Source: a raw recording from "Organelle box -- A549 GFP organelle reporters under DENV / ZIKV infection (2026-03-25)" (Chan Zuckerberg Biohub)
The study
Live A549 human lung adenocarcinoma cells, each well carrying one GFP-tagged organelle marker, were imaged in 3D every 6 h on a spinning-disk confocal under four conditions: two uninfected replicate wells, Dengue virus and Zika virus. The collection allows organelle markers to be compared across these conditions.

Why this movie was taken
It is one field of an uninfected control, well B1, one of 18 uninfected fields with this marker (wells A1 and B1); there are 9 Dengue and 9 Zika fields. Left panel: GFP-tagged NPM1, a nucleolus marker, as the archive's maximum projection, which may not span the cells' whole depth; shown with gamma 0.7, and the brightest parts can saturate. Right panel: label-free phase of the same field, one plane, reconstructed from brightfield. Scale 0.353 µm per pixel. There are only 4 frames, at 0, 6, 12 and 18 h after the first, so cells can move, divide or detach unseen between frames. Contrast is fixed; no correction for bleaching, drift or focus was added. No virus was added to this well. Fields of one well may overlap and are not independent replicates. The field was not chosen for what it shows.

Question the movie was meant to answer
In uninfected cells, how do the NPM1-GFP signal and the cells seen in phase look over 18 h, and does either change, as a baseline for the infected wells?

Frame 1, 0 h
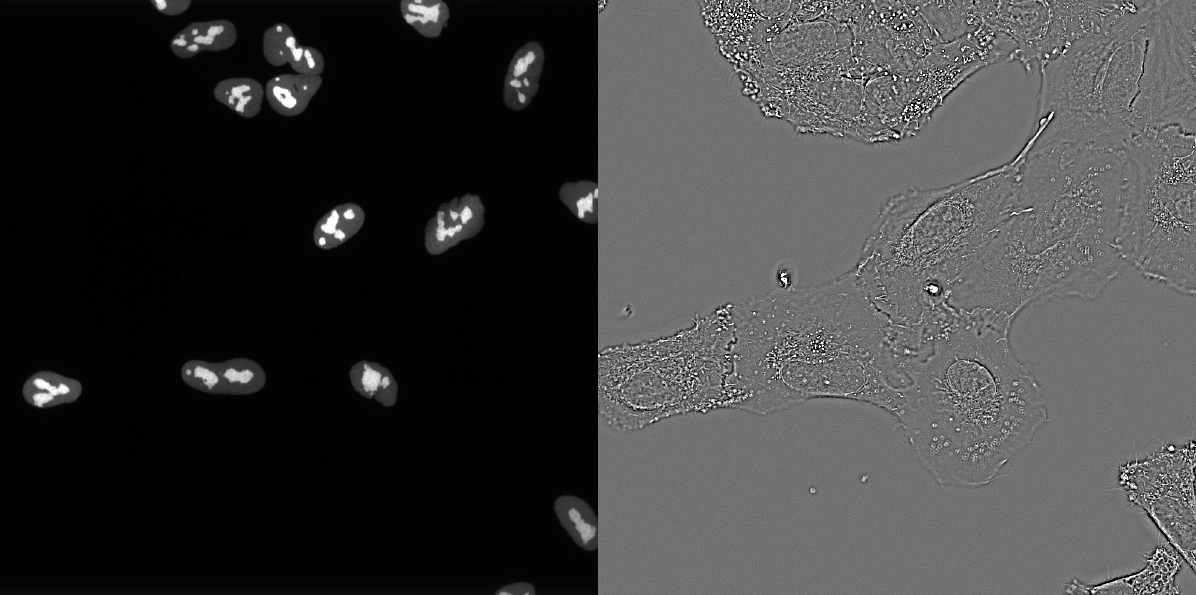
These A549 lung carcinoma cells are in interphase and seem to be making ribosomes. NPM1 is an abundant protein of the nucleolus's outer granular component, where pre-ribosomal particles are assembled. From other work, its pentamers bind rRNA and arginine-rich proteins and help the nucleolus condense as a liquid-like phase [PMC5827731, PMC4786410], while a mobile pool exchanges with the nucleoplasm. Both pools show here: each nucleus holds bright nucleoli within a dimmer nucleoplasm, and the cytoplasm is essentially dark. No cell shows the dispersed NPM1 expected when nucleoli disassemble in mitosis.

The nucleoli are mostly irregular and lobed, often several per nucleus, as expected of transcribing nucleoli; blocking RNA polymerase I typically rounds and shrinks them. One nucleolus in the upper cluster has a dark hole, perhaps an NPM1-poor interior or enclosed nucleoplasm. Nuclear shape varies too: one has a scalloped edge, and one in the chain of cells is long and gently waisted with a nucleolar mass in each half. Phase traces one continuous outline around it, so it is probably a single nucleus rather than two overlapping.

In phase, flat, granule-rich cells form a compact island and a looser chain of neighbours, with about half the field left as bare substrate to spread into. With no virus added, the next 18 h test how much nucleoli and cells vary on their own, the baseline for Dengue and Zika wells.

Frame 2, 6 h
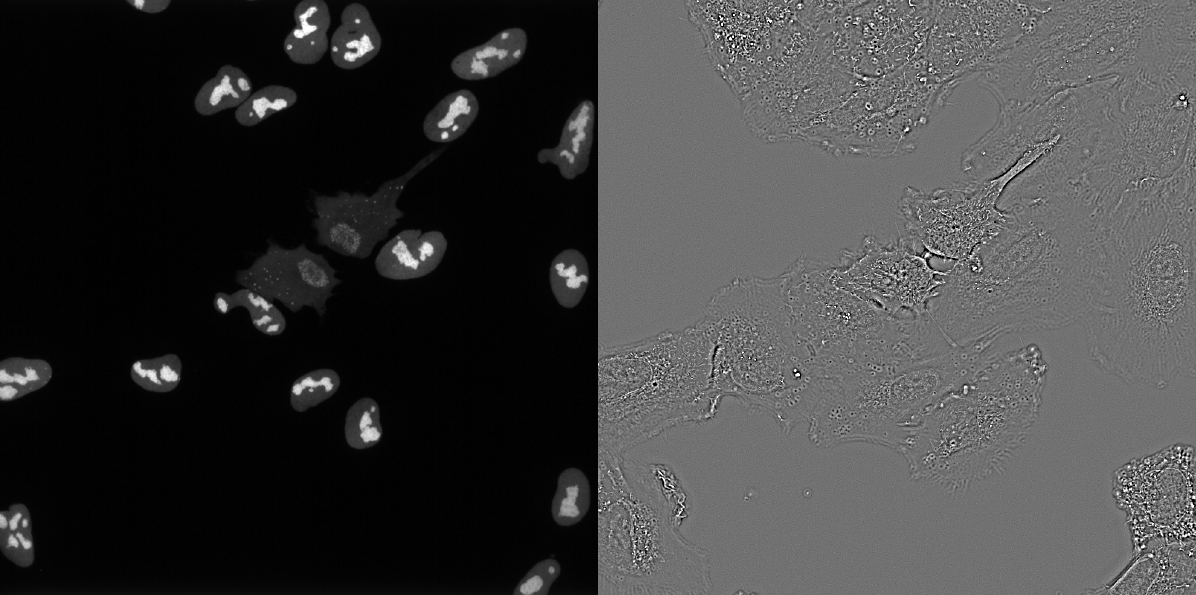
Two neighbouring cells have just left mitosis and are rebuilding their nucleoli. They are very probably sisters: small, spiky and still spreading side by side, one with a long tail, and joined in phase by dark strands that may include remains of their bridge. NPM1 is dim and shared between cytoplasm and nucleus, with many fine nuclear grains and scattered cytoplasmic dots. These match prenucleolar bodies and nucleolus-derived foci, which in other cells form as Cdk1 activity falls in late mitosis. NPM1 is then imported and gathers where rDNA transcription resumes, usually within an hour or two, so this division was probably recent. The mother cannot be identified across the 6 h gap.

Elsewhere, interphase nuclei keep bright, lobed nucleoli, so assembly seems intact. One nucleus has a deep cleft, possibly the earlier scalloped one, and two bear side lobes, one containing NPM1-rich material. Virus-free cells can therefore show dispersed NPM1 and misshapen nuclei.

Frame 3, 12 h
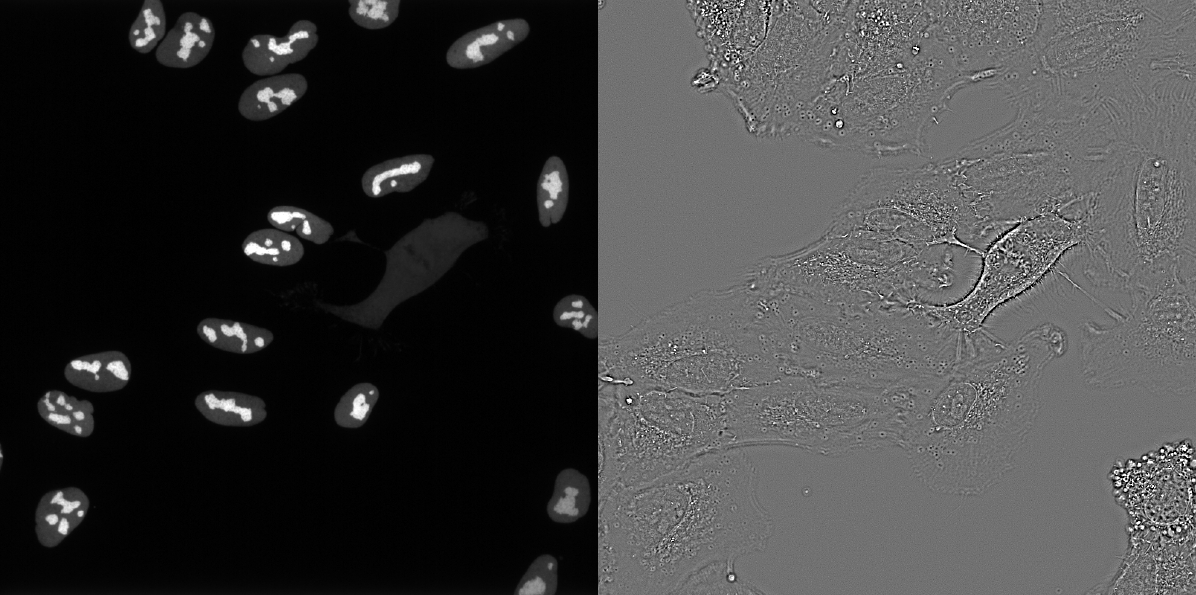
One cell is now in mitosis and has taken its nucleoli apart. Its NPM1 is dim and almost even from the cell body out into its processes, with no nuclear boundary, so the envelope has broken down. Small darker patches near the middle are probably condensed chromosomes excluding NPM1. In phase the cell has pulled into a narrow, high-contrast body, leaving thin retraction fibres on the substrate, but is not fully round. This suggests prometaphase or metaphase; in other cells, Cdk1 activity shuts down rDNA transcription and releases NPM1. The cleft nucleus seen nearby at 6 h may be its source.

No nucleus now has the fine grains of the 6 h sisters. Two adjacent nuclei close to their old position, with bright, lobed nucleoli, are probably theirs, reassembled within 6 h.

The other nuclei keep irregular nucleoli, though they have shifted. One is scalloped, so misshapen nuclei persist without added virus.

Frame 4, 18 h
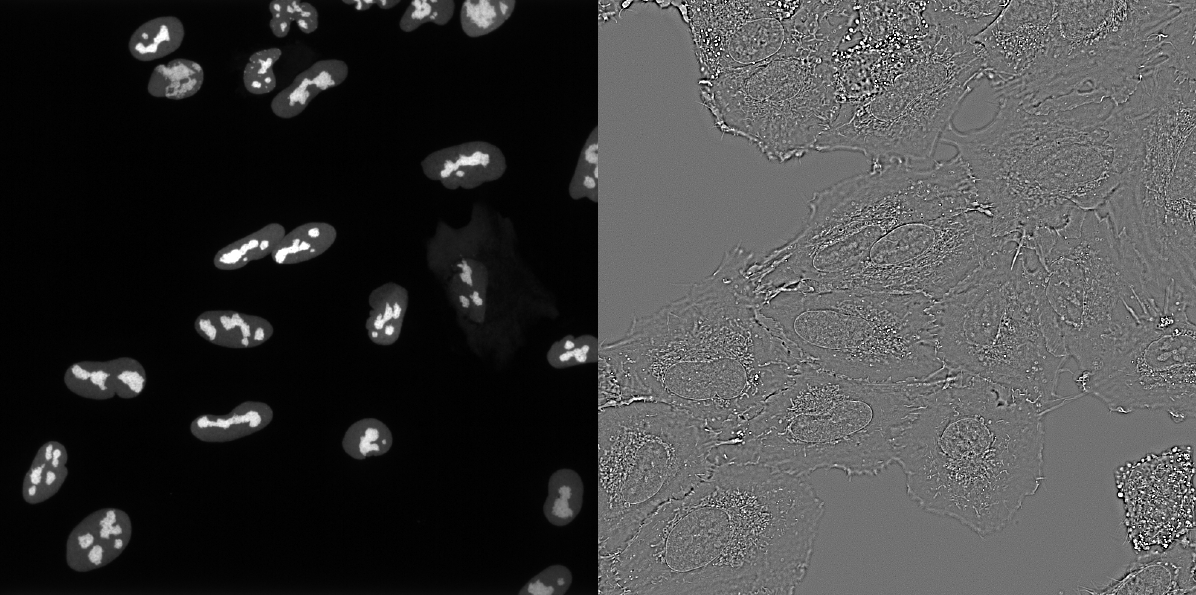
Two cells now hold NPM1 in the cytoplasm although their nucleoli have formed, so nuclear retention is incomplete in each. The cell that had probably taken its nucleoli apart is no longer seen. Near its place a flat, fully spread cell has a ragged-edged nucleus with a few nucleolar bodies; its nucleoplasmic NPM1 is less than half that of most nuclei and only modestly above its cytoplasm. It may be a late mitotic product, and in other uninfected fields spread post-mitotic pairs can still hold cytoplasmic NPM1, so spreading alone does not exclude this. Its poor nuclear accumulation also fits a leaky envelope, perhaps after faulty division or mitotic slippage. The adjacent nucleus, with no cytoplasmic NPM1, could be a sister or a migrant.

The second cell, in the upper cluster, has much fainter cytoplasmic NPM1 around an indented nucleus whose nucleoplasm is as bright as its neighbours'. That suggests nearly finished import or a slight leak. In phase it is compact and more coarsely granular than the cells around it, so stress is possible too.

The presumed 6 h sisters still lie side by side with bright nucleoli. Another upper nucleus has mottled, dispersed nucleolar material, and one is strongly lobed. Spreading cells have closed much of the central gap, while a lower-right cell stays compact and granular, as it was earlier. Cytoplasmic NPM1 and irregular nuclei therefore belong to the virus-free baseline.

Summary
In these A549 cells, NPM1 gathers in the nucleolus, where pre-ribosomal particles are assembled, and a dimmer pool fills the nucleoplasm. At 0 h every visible nucleus is in interphase with bright, mostly lobed nucleoli, and the cytoplasm is essentially dark. At 6 h two small neighbouring cells, very probably sisters, have NPM1 in both cytoplasm and nucleus with fine nuclear grains, as expected when nucleoli rebuild after mitosis. By 12 h two adjacent nuclei near their old position, presumably theirs, have bright nucleoli. A third cell then has nearly even NPM1 with no nuclear boundary, probably in prometaphase or metaphase. At 18 h a flat cell near its place has nucleolar bodies but still holds NPM1 in its cytoplasm, and a granular cell in the upper cluster shows a fainter cytoplasmic pool. Nearly all other cells keep compact nucleoli while they move, spread and close much of the central gap. The field goes from about 15 nuclei to just over 20, with most of the rise by 6 h, through division, probably with migration across its edges.

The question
The movie answers partly. Interphase cells show no lasting change: typical nucleoplasmic NPM1 is steady across the four frames, and nucleolar brightness varies little and without trend, although some nucleoli saturate. The NPM1 changes that stand out are confined to a few cells: the post-mitotic pair at 6 h, the mitotic cell at 12 h, and at 18 h two partly retaining cells and one mottled nucleus. In phase, cells become more numerous and spread from about half of the field to nearly four-fifths, though compact, coarsely granular cells remain, notably at the lower right and in the upper cluster. Two other uninfected fields, one from each well, also contain mitotic or post-mitotic cells, cells with nucleoli but cytoplasmic NPM1, and lobed nuclei. Diffuse NPM1 or misshapen nuclei alone therefore cannot mark infection. Fields with 6 h gaps cannot give rates or link every cell to its parent, and so few do not show how far replicates vary.

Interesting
1. Two cells at 18 h have nucleoli but cytoplasmic NPM1. In the flat one the nucleoplasm is less than half as bright as in most nuclei, while in the upper one it is normal and the cytoplasmic pool faint. This could be early and late stages of mitotic recovery, or a leaky envelope after faulty division in the first and a slight leak in the second. I have low confidence in the cause. Imaging every 5–10 min with an NLS reporter and a lamin marker would separate these.

2. Some elongated nuclei at 12 and 18 h hold one rod-like nucleolus along their long axis. Nucleolar fusion, or nuclear stretching as cells spread, could produce this. The shape is clear, the cause a guess. Tracking fusion in 3D on micropatterns that set cell shape would test it.

3. The compact, granular cell at the lower right keeps a dimmer, simpler nucleolus than most cells, from 0 to 18 h, and the nucleus just below it is similarly dim. A shared cause is therefore likely: related cells with low GFP expression, nuclei partly outside the projected depth, or uneven illumination; stress with reduced rRNA synthesis is also possible. I am confident of the dimness, not its cause. EU labelling of new RNA, a death dye, full-depth stacks and a flat-field image would distinguish these.

